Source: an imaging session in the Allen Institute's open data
# Drinking turns down motor cortex neurons even while light is driving them

A laser can make ten chosen neurons in motor cortex active on command, but the rest of the brain still has a say in how active they become. In this mouse, ten such neurons were driven for almost two seconds at a time, and their activity brought a water spout to the mouth. On some trials the water came while the light was still on. Within a fifth of a second of the first lick the cells' activity was falling. The ensemble lost 15 to 19% of its response, and several cells lost a quarter or more. On trials when the water came after the light, the same cells held their level.

The light thus exposed something that calcium imaging normally misses. Many upper-layer neurons are nearly silent, and a silent cell cannot show that it is being held down. Once driven, most of these cells proved to be suppressed during drinking. The same ten minutes also caught one neuron acquiring a large response to drinking, and three others losing much of their response to the start of a trial. All of this comes from twenty hand-picked cells in one session in one mouse.

## The circuit and the experiment

Layer 2/3 of motor cortex contains excitatory pyramidal neurons that connect to one another, recruit local inhibitory cells and project down to the output neurons of layer 5. Its activity can be reshaped quickly. In the usual brain-computer interface task, a mouse learns within minutes to raise one neuron's activity to bring a spout closer, and local connectivity changes as it learns (a 2026 preprint, PMC12991118).

Here the experimenter supplied the activity. The mouse, a head-fixed female of seven months, was bred so that excitatory neurons made both the calcium indicator GCaMP6m and the light-gated channel ChRmine. Twenty cells, 125 µm deep in primary motor cortex, were imaged 16.5 times a second. Activity is given as ΔF/F, the rise in fluorescence relative to rest, so a value of 1 is a doubling.

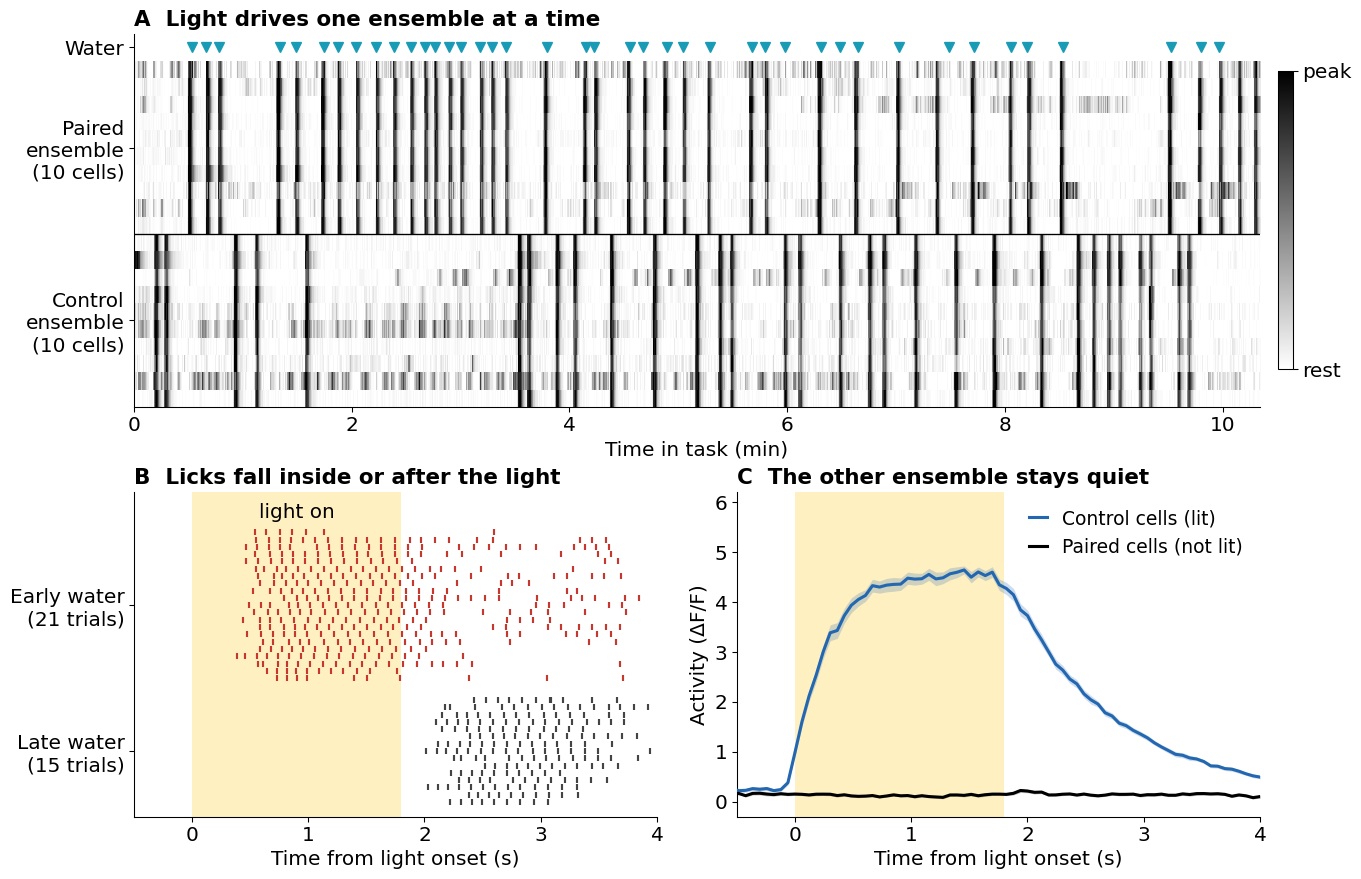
The cells formed two ensembles of ten (panel A). Every 5 to 13 seconds a second laser drove one ensemble for about 1.8 seconds, a timing read from the cells' own responses. One ensemble, here called paired, was connected to the spout motor, and water followed within three seconds on 38 of its 41 activations. The other, the control ensemble, was followed by water on only 2 of 31. Afterwards the twenty cells were targeted one at a time to see which influenced which.

An apparent quirk of the apparatus made the central comparison possible. When the previous stimulus had also gone to the paired ensemble, the spout moved at once. Otherwise it waited until the light ended. This gave 21 early-water trials, with the first lick a median 0.55 seconds into the light, and 15 clean late-water trials, with the first lick at 2.22 seconds (panel B). The same cells therefore received the same kind of stimulus with and without drinking.

## Ten strongly driven cells do not recruit the other ten

The targeted cells followed the light almost without fail. They rose by more than 0.5 ΔF/F in 716 of 720 opportunities, to a median plateau of 5.1 (range across cells, 1.7 to 7.4). The typical cell reached half its plateau in 0.18 seconds and fell halfway back 0.57 seconds after the drive ended. Neither ensemble kept itself going.

The unlit ensemble barely moved (panel C). With drinking excluded, control cells changed by −0.06 ΔF/F while the paired cells were driven, and paired cells by −0.03 in the reverse case, about one percent of the driven response. Even this dip was mostly the fading glow of the cells' own previous stimulus. When that lay more than eight seconds back, the change was −0.02 ± 0.02 (mean and standard error, both directions together). No single cell was significantly excited during the light.

The lack of spread fits a circuit in which excitation is short-ranged and held in check by inhibition. In the preprint above, stimulating ten motor cortex neurons excited cells within about 60 µm on average and had weaker, often negative, effects farther away. No such inhibition was detected here, but quiet cells would reveal little of it.

## Drinking suppresses the driven cells

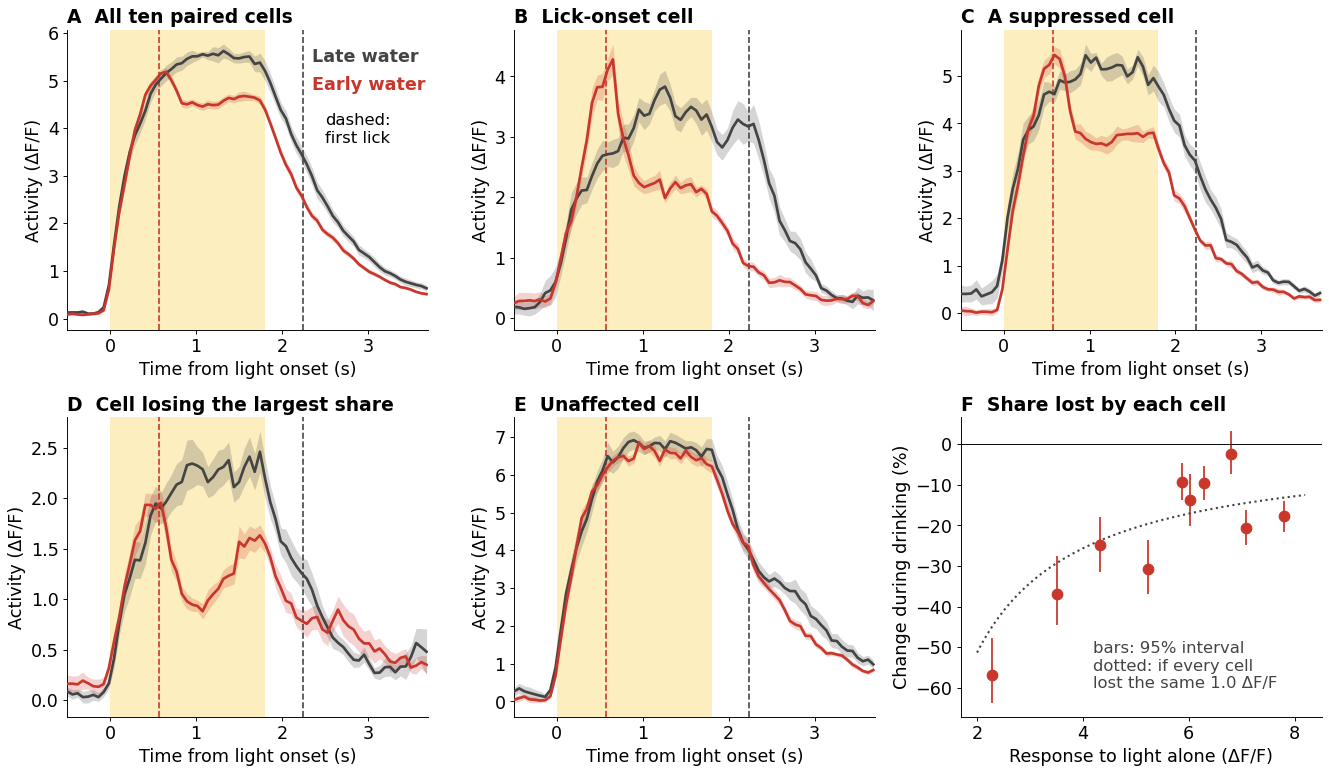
On early-water and late-water trials the paired ensemble climbed to the same level, differing by only 1% around the time of the early first lick. Then the two curves parted (panel A; yellow marks the light and shading the standard error). Between 0.85 and 1.3 seconds into the light, activity was 19% lower if the mouse was drinking. The ensemble fell after the first lick on nearly all of the 21 early-water trials, by 13% on average, over a stretch in which it otherwise rose by 11%.

Nine of the ten cells were significantly lower, but very unequally. Four lost 25%, 31%, 38% and 57% of their response, five lost 10 to 20%, and one was unaffected (panels B to E). The amount lost, 1.0 ΔF/F on average, was unrelated to how strongly light drove the cell, so the weakest responses lost the largest share (panel F). That looks more like subtraction than scaling, although the indicator may be too near saturation in the brightest cells to show their full loss.

The fall kept time with the mouse's behaviour. In the four most affected cells it was steepest a median 0.17 seconds after the first lick, and it came later on trials when the lick came later (r = 0.74, p = 0.0001). Unlit cells fell too. One spontaneously active control cell dropped from 0.47 to 0.07 ΔF/F as drinking began, declining after 35 of 39 rewards.

Fatigue is the most serious rival, because early-water trials followed shorter rests, a median of 9 seconds against 21. It is real: control cells responded 14% less when they had rested under 12 seconds, as expected of a light-gated channel that recovers slowly. But fatigue had a different shape. It lowered the response from the outset and produced no fall in mid-stimulus. The last two paired activations, which followed short rests and drew no licks, were likewise low overall but had no such fall. Conversely, the well-rested control ensemble fell by 15% and 6% on the two occasions when water arrived during its light. Allowing for rest and time in the session left a drinking effect of 15 ± 4%, significant in seven paired cells.

Licking can also shift the brain and dim a cell. Late-water trials test this, since the cells were still glowing from the light when licking began. Relative to its level as the light ended, their fading fluorescence was 99% of that on early-water trials, when licking had largely stopped (95% interval, 94 to 105%). The cell that lost 57% was an exception, at least a third dimmer, so its figure deserves caution. Recorded sideways motion during licking was typically 0.2 µm, but the record missed brief jolts and did not track depth, so cells slipping off their light spots cannot be fully excluded. Background fluorescence is an unlikely source: quiet cells dimmed by about a tenth or less of the amount lost by the four most affected cells.

The probable mechanism is synaptic inhibition, a withdrawal of background excitation, or both. Inhibition has support from other work. Interneurons in primary motor cortex respond to reward (PMC8856656), and fast-spiking interneurons in the neighbouring premotor area fire early and for long periods during licking (PMC10255067). No interneurons were recorded here. Water and licking also arrived together, so either could be the trigger.

## A brief excitation comes before the suppression

One paired cell did the opposite just before it was suppressed (panel B above). At the early first lick its activity was 56% higher than under light alone. On late-water trials, with the light already off, it produced a separate burst of about 1.2 ΔF/F, rising on 13 of 15 trials. The burst began roughly 0.2 seconds before the tongue touched the spout. The cell also tended to rise, by about 0.5, as control stimuli ended without water, but the burst's timing followed the lick (r = 0.84). A second cell gained 22% at the early first lick and then also fell below its light-only level.

The burst could be a response to the approaching spout or part of the command to lick. The cell burst once when the mouse licked a spout that had been still for seconds, and once when the spout arrived and no lick registered. It was often active at other times too, so these single events cannot decide.

In either case, natural input added to the artificial drive and then subtracted from it, all within about half a second. Excitation followed by locally recruited inhibition would produce this sequence, though that is an interpretation. The pattern of activity present when water arrived was thus partly the animal's own, whatever the laser specified.

## One neuron acquires a response to drinking

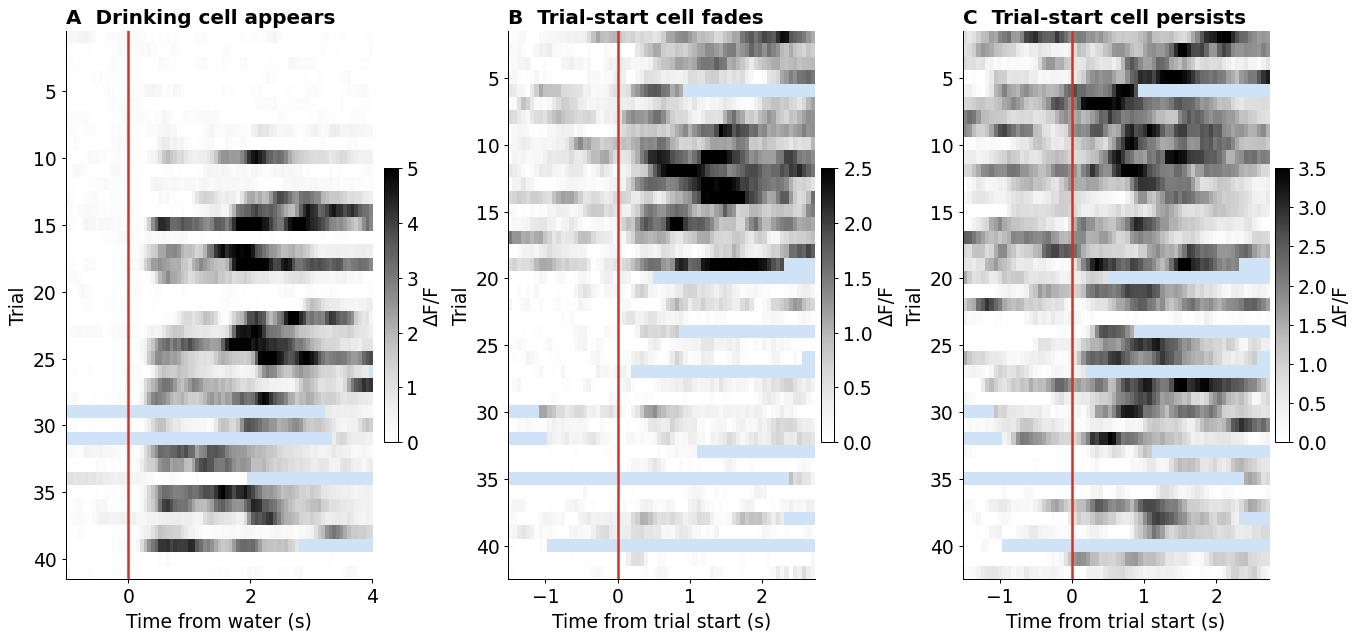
One control cell ran against the general suppression, and it did not do so from the start (panel A; each row is a trial, and blue hides periods when the cell was lit or recovering). It gave no large response to any of the first nine rewards, with only faint hints on the eighth and ninth. On the tenth, 2.4 minutes into the task, it burst. From then on it exceeded 1 ΔF/F after 22 of the 28 rewards that could be assessed.

These responses were large. Their median peak was 4.5 ΔF/F, more than half of what the laser drew from the same cell. They began a median 0.33 seconds after the water, just after the paired cells fell, and often peaked about two seconds after it, when the main bout of licking was over. Once the response had appeared, 86% of the cell's strong natural activity fell within 4.5 seconds of a reward, a window covering 37% of the time.

The amount of licking does not explain the onset. The mouse made a median of 19 licks per reward over the first nine rewards, and 19 over the next eighteen. Nor had the cell simply come into focus. Light was already driving it to 5.9 ΔF/F beforehand, against 7.7 later. Its response also did not come from pairing its own stimulation with water, because the only two such pairings happened more than three minutes after the first burst. Its size did not follow the number of licks, and four of its six failures came with ordinary licking.

In a conditioning study spanning a week, motor cortex pyramidal neurons as a population responded to novel rewards and then habituated (PMC8856656). This one cell went the other way within minutes. One guess is that an existing input grew, or inhibition relaxed, until the cell crossed its threshold for bursting. A change in how the mouse swallowed or held its paws could look the same, and there was no video to check.

## Trial-start cells fade when the run of easy rewards ends

Four other control cells became active when the spout withdrew and the next trial was cued. This always happened 3.7 seconds after the water, so they could be following the cue or the end of drinking. They were active while the mouse waited and fell quiet when it drank. Three of them weakened together about 3.5 minutes into the task.

The clearest (panel B above) rose by 0.88 ΔF/F at trial starts up to the nineteenth trial and by only 0.16 afterwards. The share of unlit time in which it was active collapsed from 36% to 1.4%. The other two went from 0.35 to 0.13 and from 0.18 to 0.01. The fourth cell kept its trial-start response, 0.79 before and 1.01 after (panel C), although its share of active time also fell, from 48% to 22%. Drifting focus may contribute, since the three fading cells also lost about a third of their response to light. That is too little to explain their losses of 63% or more.

The change coincided with the end of a run of 13 consecutive paired stimuli, each bringing water. After that, control stimuli returned and waits lengthened. The fading cells might carry expectation of quick reward, or a posture that goes with it. Alternatively, renewed stimulation of these very cells may have lowered their excitability. Neither guess fits neatly, because two of the three already responded before the run, amid long waits and control stimuli. The transition happened once and was identified by eye, so its timing could be coincidence.

## Excitation between single cells stays inside each ensemble

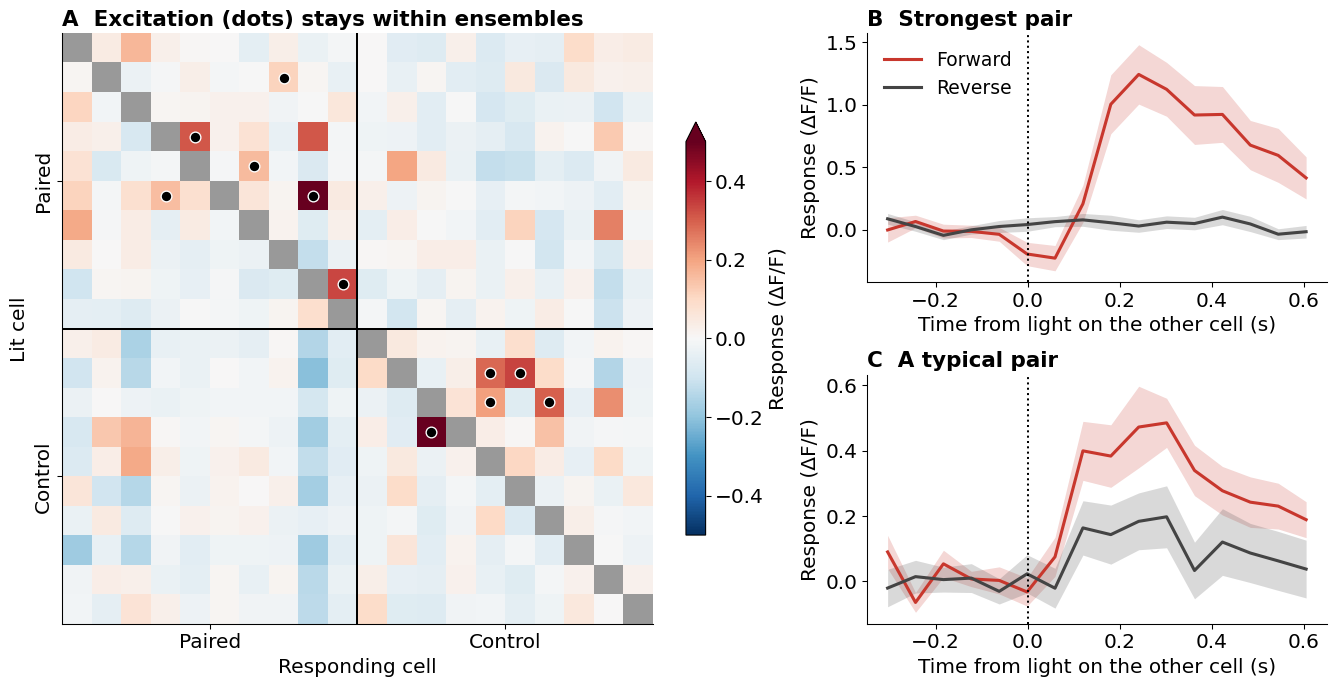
Starting just over a minute after the task, each cell was stimulated briefly 17 to 33 times, with a four-spot pattern that may also have lit unrecorded cells. Most had no detectable effect on most others. Of 380 directed pairs, 11 showed significant excitation and one showed suppression. All 11 excitatory effects lay within an ensemble: 11 of 180 such pairs, against none of the 200 pairs between ensembles (panel A; p = 0.0002 against shuffled membership). The effects were repeatable. When candidate pairs were picked from alternate trials, 17 of 18 picks were positive on the remaining trials.

The median effect was 0.30 ΔF/F, about 7% of the stimulated cell's own response. The strongest reached 21%, with nothing in the reverse direction (panel B). No pair was significant both ways, although some had a weak reverse trace (panel C). Members of an ensemble were also slightly more correlated between stimuli during the task, 0.11 against 0.06 for cells in different ensembles.

It is tempting to conclude that cells driven together had wired together. The 11 effects halved between the first and second halves of the five-minute test, from a mean of 0.45 to 0.23, while the stimulated cells' own responses fell only 6%. A fading potentiation would do that. But so would a slight loss of light sensitivity in cells brought just to threshold by stray light.

There is also a simpler account of the whole pattern. The ensembles may have been two spatial clusters. Neighbours are more likely to be connected, to catch stray stimulation light and to contaminate each other's fluorescence. Cell positions and the responses from before the task were not available. The session therefore shows two separate groups, but cannot show that synapses link their members or that stimulation created them.

## Reward left no detectable mark on the paired ensemble

If reward had strengthened whatever was active just before it, and the two ensembles began alike, the paired ensemble should have pulled ahead of the control. It did not. It contained six of the excitatory pairs and the control ensemble five. Average influence within the paired ensemble exceeded that within the control by only 0.01 ΔF/F (p = 0.45). Its response to light, when rested and without drinking, changed by −10 ± 6% over ten minutes, much like the control's −6 ± 6%.

The mouse did not get faster either. Its first lick landed about 0.45 seconds after the spout began to move, whether that movement came early or late, and with no trend across trials. Licks were registered only on contact, so anticipation would have been hard to see.

Some forty pairings may simply be too few, and a nearly saturated indicator could hide a gain. The suppression suggests a further, speculative reason: the circuit turned the paired cells down just as the reward arrived. Natural activity did shift, but in both ensembles. Two paired cells, active for 4% and 1% of their unlit time at first, were active for 29% and 13% of it in the last few minutes. What the session shows most clearly is that the same light produced different activity depending on what the mouse was doing.

